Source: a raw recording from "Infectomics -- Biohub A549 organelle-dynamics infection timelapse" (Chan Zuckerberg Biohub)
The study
Live A549 human lung adenocarcinoma cells carrying fluorescent reporters are imaged in 3D over time on a combined label-free and light-sheet microscope (Mantis), in three conditions: uninfected, dengue virus (MOI 5) and Zika virus (MOI 5), with 81 fields each.

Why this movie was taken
It is one field of the uninfected control well (B2; no virus or vehicle added), collected for comparison with the infected wells; it was not chosen for any event and may be uneventful. Left panel: fluorescence, green = CAAX-mScarlet (plasma membrane), magenta = H2B-IFP (nucleus). Right panel: label-free phase of the same field, one plane. There are 11 frames, 120 min apart, from 5 h to 25 h after the other wells were infected (taking the archive's 'hours post perturbation' as the first frame); 0.260 µm per pixel. Fluorescence is a projection that may not span the cells' whole depth, shown at gamma 0.7 with fixed contrast; the brightest parts can saturate. Bleaching, drift and focus are not corrected. Events shorter than 2 h can be missed. Fields of one well can overlap, so they are not independent replicates.

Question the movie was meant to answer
How do the membranes, nuclei, shape, position and number of uninfected A549 cells behave over these 20 h, as a baseline for the infected wells?

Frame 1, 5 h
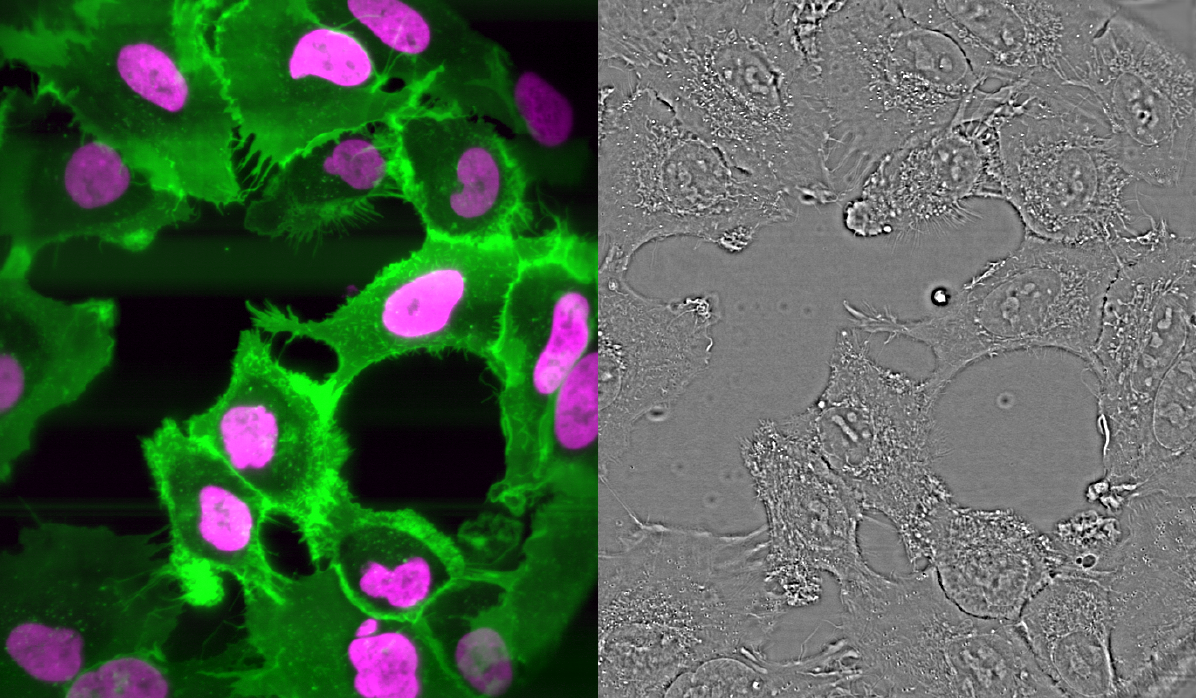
This is a sheet of A549 cells, an epithelial-like line from a lung adenocarcinoma, growing uninfected on a flat substrate. CAAX-mScarlet is anchored in the inner leaflet of the plasma membrane by a lipid tail, so it outlines contacts, ruffles and filopodia. H2B-IFP is built into nucleosomes and reports nuclear shape and chromatin condensation. In such cultures, actin-driven protrusion, substrate adhesion, actomyosin tension and division together determine how cells spread and fill space. The series tests how far these alone change shape, position and number over 20 h, so that later differences in infected wells can be judged.

At 5 h the sheet is incomplete. About 18 nuclei, some cut by the field edge, surround open substrate. Cells bordering the round gap have smooth, inward-curving edges, as expected of a contractile cortex pulled between adhesions. Other cells carry fringes of fine spikes, either filopodia or retraction fibres; one frame cannot separate them. Membrane signal is strongest at contacts and ruffled margins, probably because membranes overlap or fold there.

The nuclei look interphase, with H2B-poor nucleoli and no metaphase plate. Several are indented or lobed, and one near the bottom has a small chromatin body beside it, perhaps a micronucleus. H2B level varies between cells, probably reflecting reporter expression. Phase shows granular organelles around the nuclei, and most cells are flat and well spread.

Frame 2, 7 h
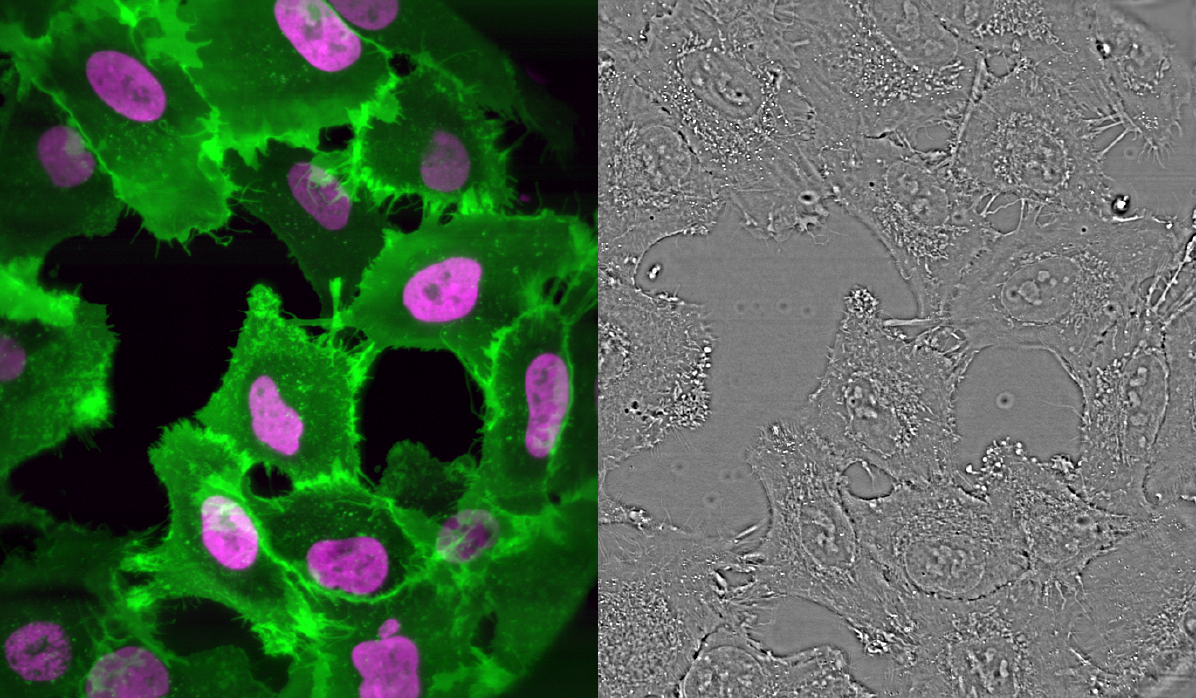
The cells are rearranging the sheet by protruding and retracting, and one of them is entering mitosis. At the lower left, the nucleus that was smooth and triangular at 5 h is now round and filled with coarse, condensed chromatin threads, while phase-dense organelles spread over and around it. This is prophase, before the envelope breaks down.

The round gap shrinks from about 1,300 to 700 µm², mainly because a small cell at its lower right pushes a ruffled, spiky lamella into it, probably through Arp2/3-driven actin growth, while the remaining edge stays smooth, as expected if tension still holds it. Above, another cell has spread a thin sheet into the larger left-hand gap. The cell bordering the top of the round gap has broadened, and its thick junction with the cell between the two gaps is reduced to thin strands. Some spikes there are therefore probably retraction fibres or membrane tethers left as the cells part. Open substrate also appears near the bottom and upper right, so cells are redistributing rather than simply closing gaps.

The lobed nucleus below the gap has become rounder and the one to its left longer and smoother. Such indentations can thus be reversible, probably set by cytoskeletal forces and cell spreading. The small chromatin body beside the bottom nucleus persists and now nearly touches it, so a nuclear bleb is as likely as a micronucleus.

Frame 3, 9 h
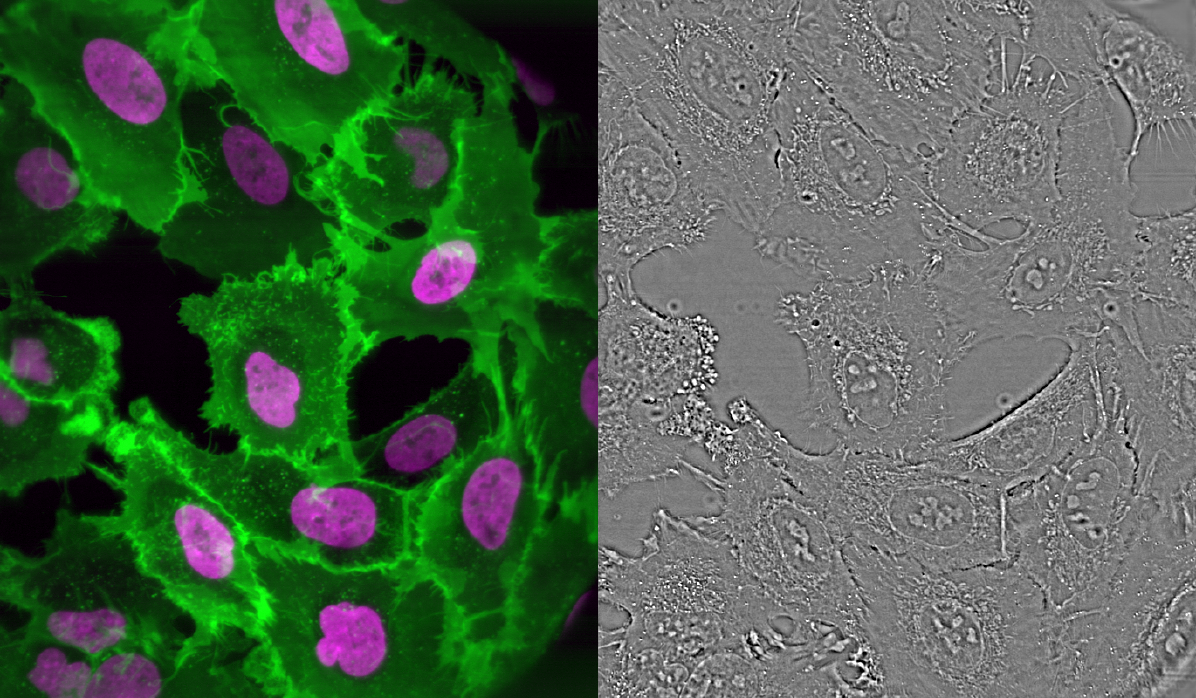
The cells have completed a division and are closing space mainly by moving whole cells, with nuclei following the protrusions. At the lower left, two smaller, smooth nuclei with several nucleoli now lie where the prophase nucleus was at 7 h, beside the large neighbour that was already there. They are most likely its daughters in early G1, so mitosis was finished within the 2 h interval.

The small cell that sent the ruffled lamella into the round gap has brought its nucleus about 27 µm forward, and its front is now smooth and taut, consistent with a switch from Arp2/3-driven protrusion to actomyosin tension. The cell formerly on the gap's right has apparently moved down behind it. The cell spreading into the larger gap has also advanced its nucleus into the new area.

Below the cell that lies between the two gaps (the central cell), two neighbours have extended toward the left-hand cells and now touch them through ruffled membrane, splitting the open substrate.

A second nucleus at the left edge could have entered from outside or come from a division missed there. The small chromatin body now lies almost entirely over the notch of its lobed nucleus, which does not tell a bleb from an overlapping micronucleus.

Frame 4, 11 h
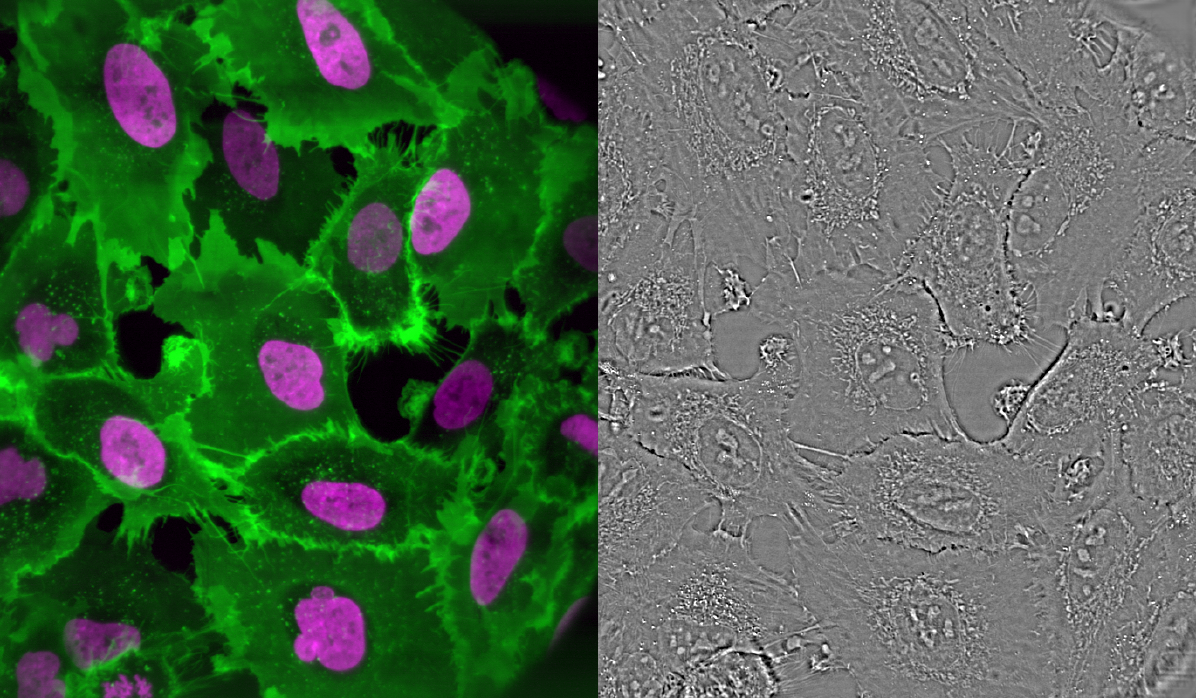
The cells are filling most of the large left-hand gap by spreading and migrating. The central cell was compact at 9 h, with a spiky margin and short surface projections; it is now broad and smooth, with thin, jagged lamellae reaching over or under the cells above. It has probably unfolded microvilli and ruffles as a membrane reservoir while actin drove the lamella outward, as spreading epithelial cells draw membrane from surface folds (PMC3728925). Its nucleus is somewhat wider, as expected if spreading flattens it. To its lower left, a neighbour has carried its nucleus about 30 µm up and left, so whole-cell migration fills the gap too.

Below the central cell, the other neighbour has withdrawn its long leftward arm and become oval, with spikes along its edge, at least some probably retraction fibres. The H2B-dim cell at upper right has moved down past its brighter neighbour and drives a ruffled, filopodia-rich front into the round gap, so protrusion there has resumed.

At the bottom left, a second cell is in mitosis: the large nucleus next to the two recent daughters has become separate, bright chromosome arms inside a rounded, phase-dark-rimmed cell, as in prometaphase. The nucleus near the bottom remains lobed, and its small chromatin body again protrudes, still touching it.

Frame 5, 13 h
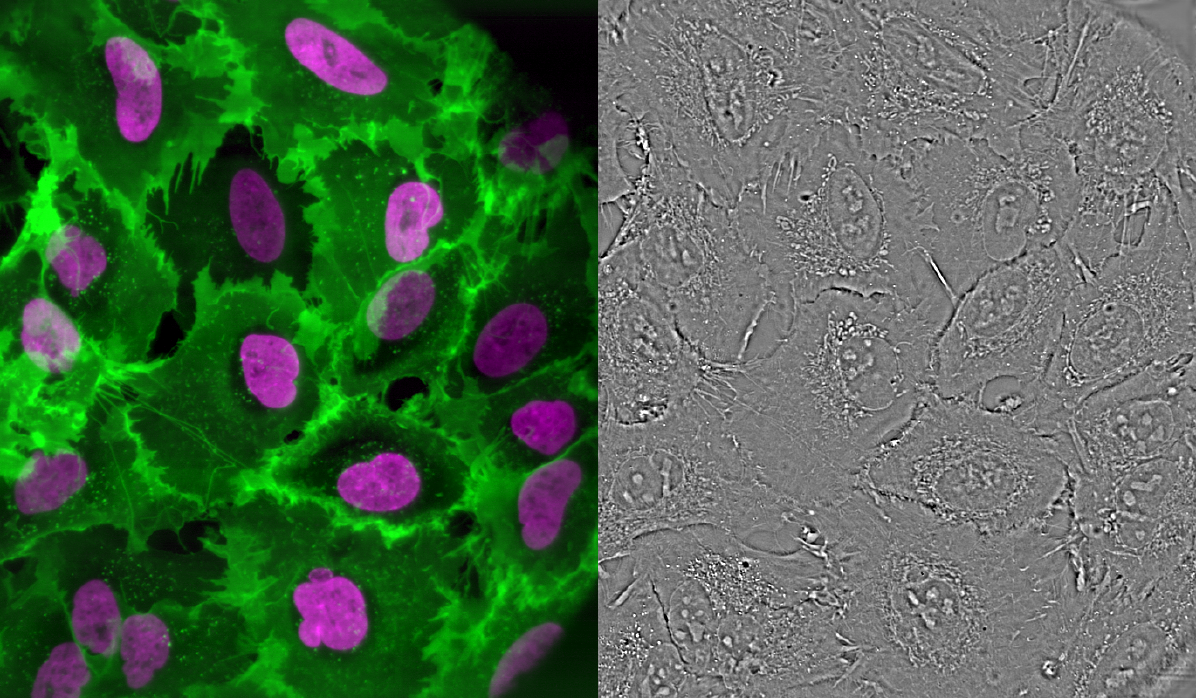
The cells are closing the sheet from several sides. The H2B-dim cell that had a filopodia-rich front at 11 h has carried its nucleus down with it and now fills most of the round gap; only about 50 µm² remains, and its margin is mostly smooth, as if protrusion has given way to tension again. Jagged lamellae overlap neighbours, including over part of this cell's nucleus.

On the left, the cell below the second gap has apparently continued up and left, its nucleus moving some 35 µm in 2 h. A fan of spikes and long membrane strands points back toward its former place, probably retraction fibres or tethers from adhesions that released late. The central cell has spread into the vacated area while its nucleus moved only about 6 µm, so filling does not always require nuclear advance.

At the lower left, the condensed chromosomes are gone and a smooth nucleus lies at their former place, probably one daughter of that mitosis; its sister would be below the field edge. The two nuclei to its upper left are the earlier pair already present at 9 and 11 h. Two cells here have therefore probably divided in succession, and no pyknotic nucleus is visible.

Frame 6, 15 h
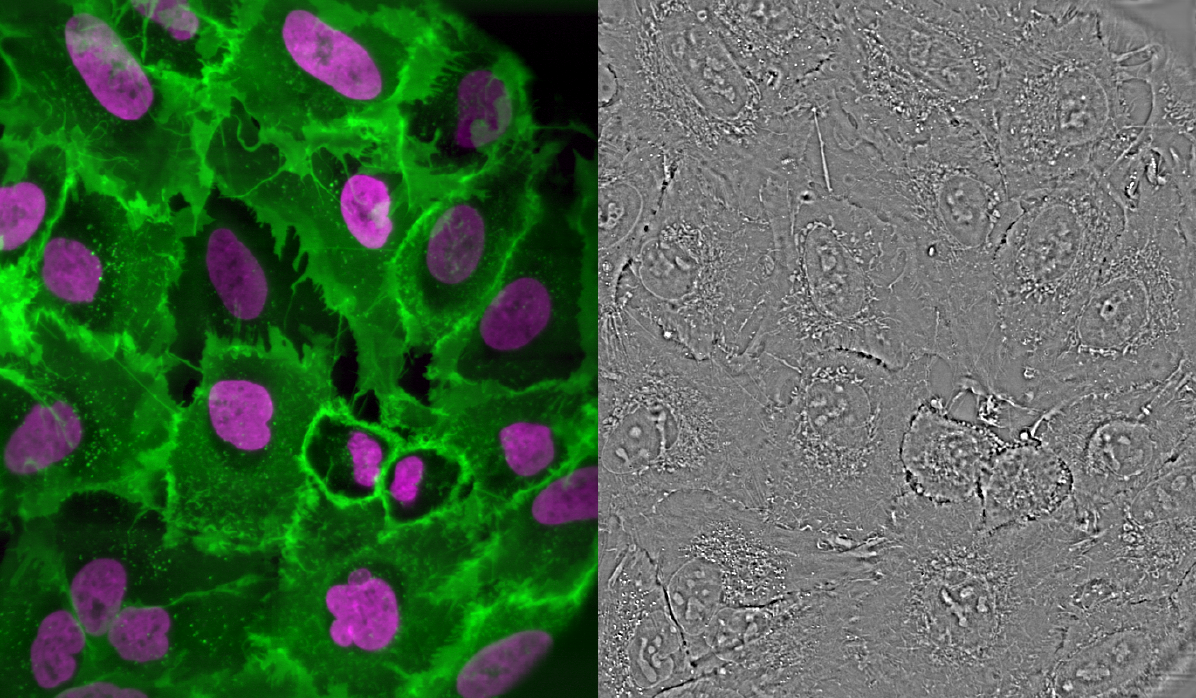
The oval cell below the round gap has divided, caught here just after its chromosomes separated. Two small cells lie side by side where it was, each ringed by strong CAAX signal, with a compact H2B-bright nucleus. The nuclei are elongated roughly parallel to each other and across the line joining the cells, as expected when anaphase plates have not fully decondensed. Both cells still look rounded in phase, so this is probably telophase or very early G1. Ingression looks well advanced, but a midbody or cytoplasmic bridge cannot be excluded.

The round gap has partly reopened as a few small holes. The H2B-dim cell that filled it has carried its nucleus back up and right, about 22 µm, and mitotic rounding probably drew the dividing cell's margin away too. Persistent spikes there are probably retraction fibres.

On the left, the central cell's nucleus has now shifted about 14 µm down and left, so it followed the earlier spreading after a delay.

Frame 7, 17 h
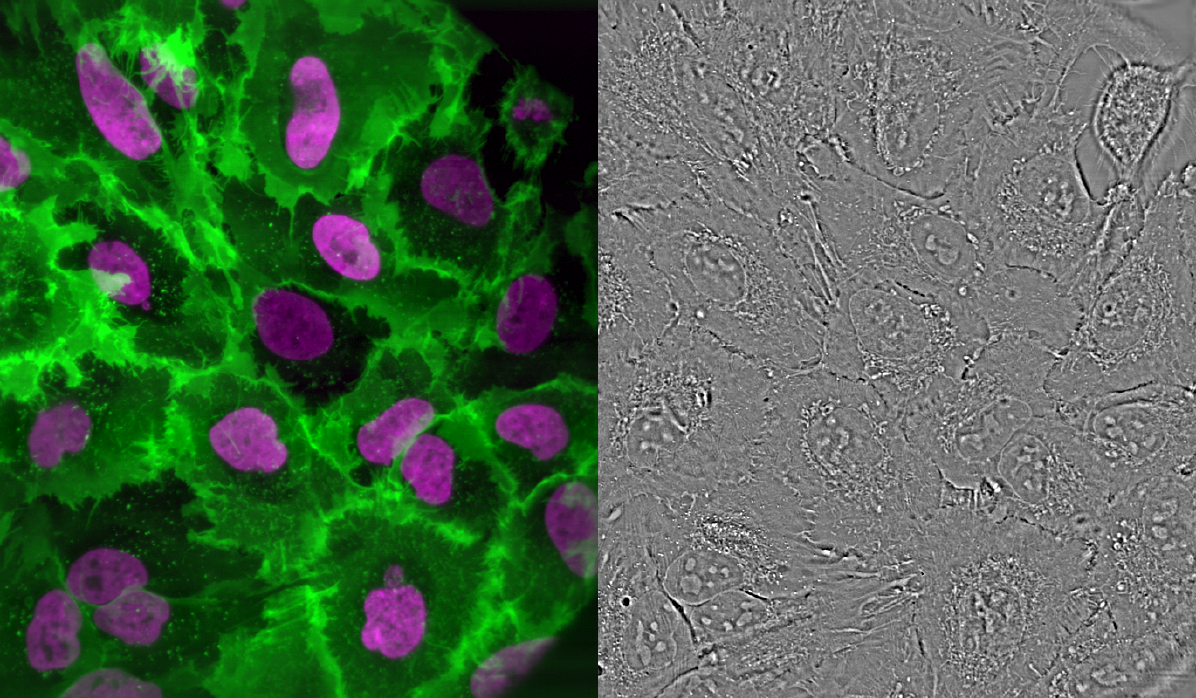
The two daughters have entered interphase and reattached. Their H2B-bright chromatin has expanded into two smooth nuclei, nucleoli have re-formed in phase, and both cells have flattened. This is consistent with early G1: the envelope has reassembled and cortical tension has fallen, letting adhesions and lamellae regrow. The nuclei stay about 14 µm apart under overlapping membrane, so the daughters have not migrated apart.

This respreading helped close the round gap. The weakly labelled cell left of it also advanced into it, its nucleus moving about 20 µm down and right and becoming less elongated.

At the upper right, one cell has rounded up beside newly exposed substrate, tethered by thin strands, with a small, patchy bar of H2B. It is probably in prometaphase or metaphase, but the weak, irregular chromatin leaves dying or detaching possible; the next frame should help.

The chromatin body on the lower lobed nucleus protrudes further, round and about half as H2B-dense as the nucleus but still touching it. Reduced DNA density is typical of blebs (PMC11883270), yet a thin micronucleus would also project dimly. A left-hand nucleus now has a ring-like chromatin body about 2.5 µm across at its edge, either a bleb or a micronucleus.

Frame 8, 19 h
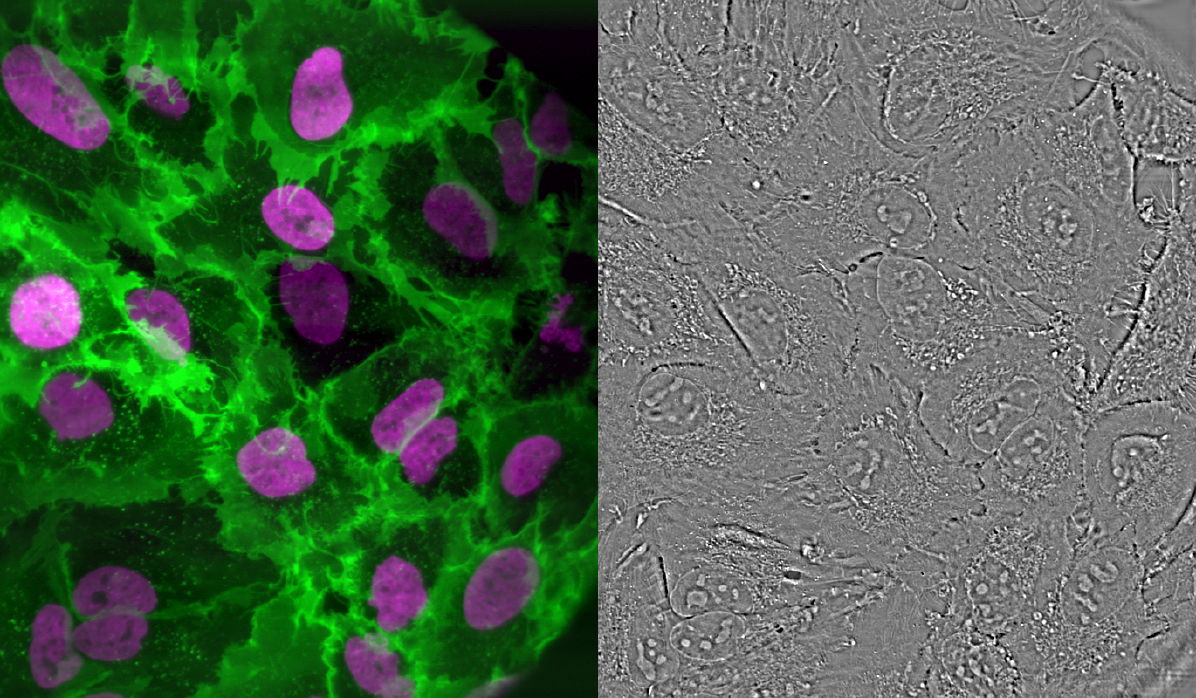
The cells are continuing to divide and rearrange within a nearly closed sheet. At the upper right, the rounded cell with a patchy H2B bar is gone, and two dim, smooth nuclei lie about 13 µm apart near its former position. They are probably its daughters in early G1, which makes dying unlikely, though one could have entered from outside.

Below them, the nucleus at the right edge has apparently become irregular clumps of H2B while its cell retains a spiky margin. This is probably prometaphase; abnormal or dying chromatin remains possible.

Near the bottom, two smaller lobed nuclei, pressed together, replace the single lobed one, each with roughly half to two-thirds of its H2B signal. A mitosis completed between frames explains this best, though entry across the field edge is not excluded. The lower one carries small buds on its upper edge.

The earlier daughters remain paired. The dark area beside them is the weakly CAAX-labelled cell spread over the former gap, with organelles in phase, not open substrate. On the left, the nucleus with the chromatin body has moved about 17 µm, the body still at its tip, while a round, H2B-bright nucleus has appeared beside it, probably by migration.

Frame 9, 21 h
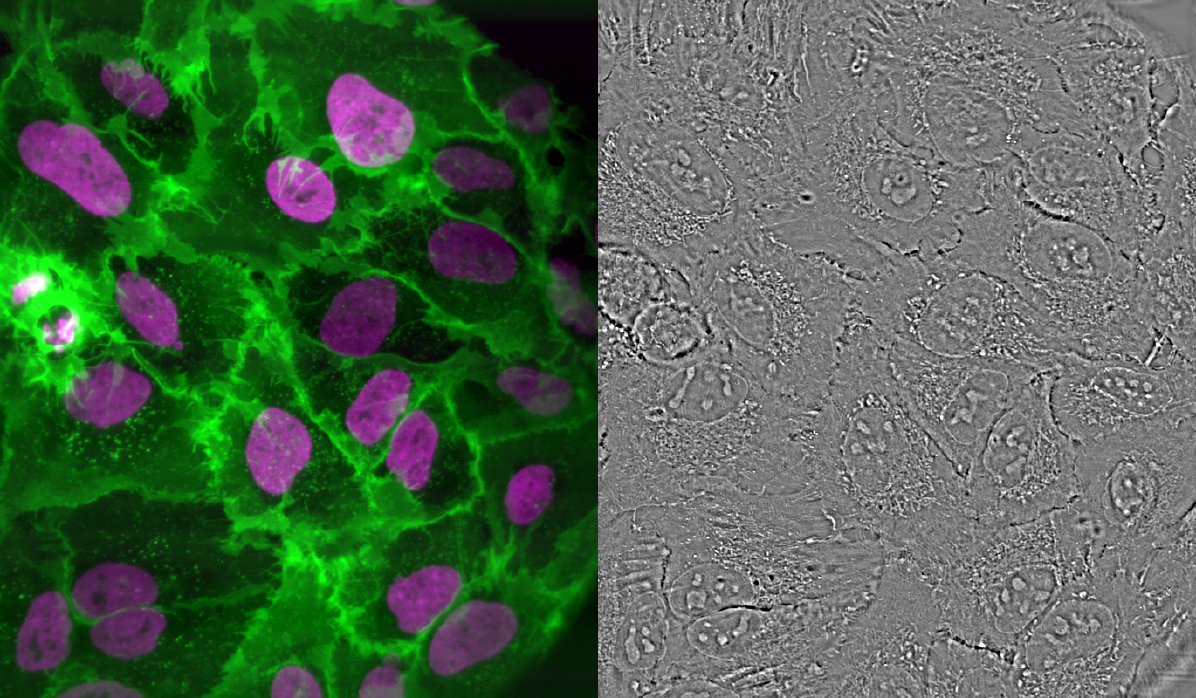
The sheet is still proliferating. The cell with the round, H2B-bright nucleus at the left edge has apparently divided: phase shows two rounded cells pressed together under intense CAAX signal, each with compact chromatin, one bar-like and the other a clumped ring. Late anaphase or telophase with tilted chromosome sets would explain the different shapes. Apoptotic fragmentation or missegregation remains possible; respreading into two interphase cells would settle it.

At the right edge, the clumped H2B has been replaced by two smooth, dim nuclei about 26 µm apart, probably daughters, which favours the prometaphase reading, although entry from outside is possible. The probable daughters above them have moved apart, from about 13 to 22 µm, and spreading cells now cover most of the exposed substrate there. The H2B-dim cell in the former round gap, the one that advanced at 17 h, has shifted about 11 µm right.

The ring-like chromatin body remains at its nucleus's tip through this movement, so a bleb or tethered micronucleus is likely. At the bottom edge, one of the two nuclei seen at 19 h now has a distinct, dim round body beside it. In HeLa cells, micronucleated mothers often produce daughters with micronuclei again (PMC2851613), but a new bleb is also possible.

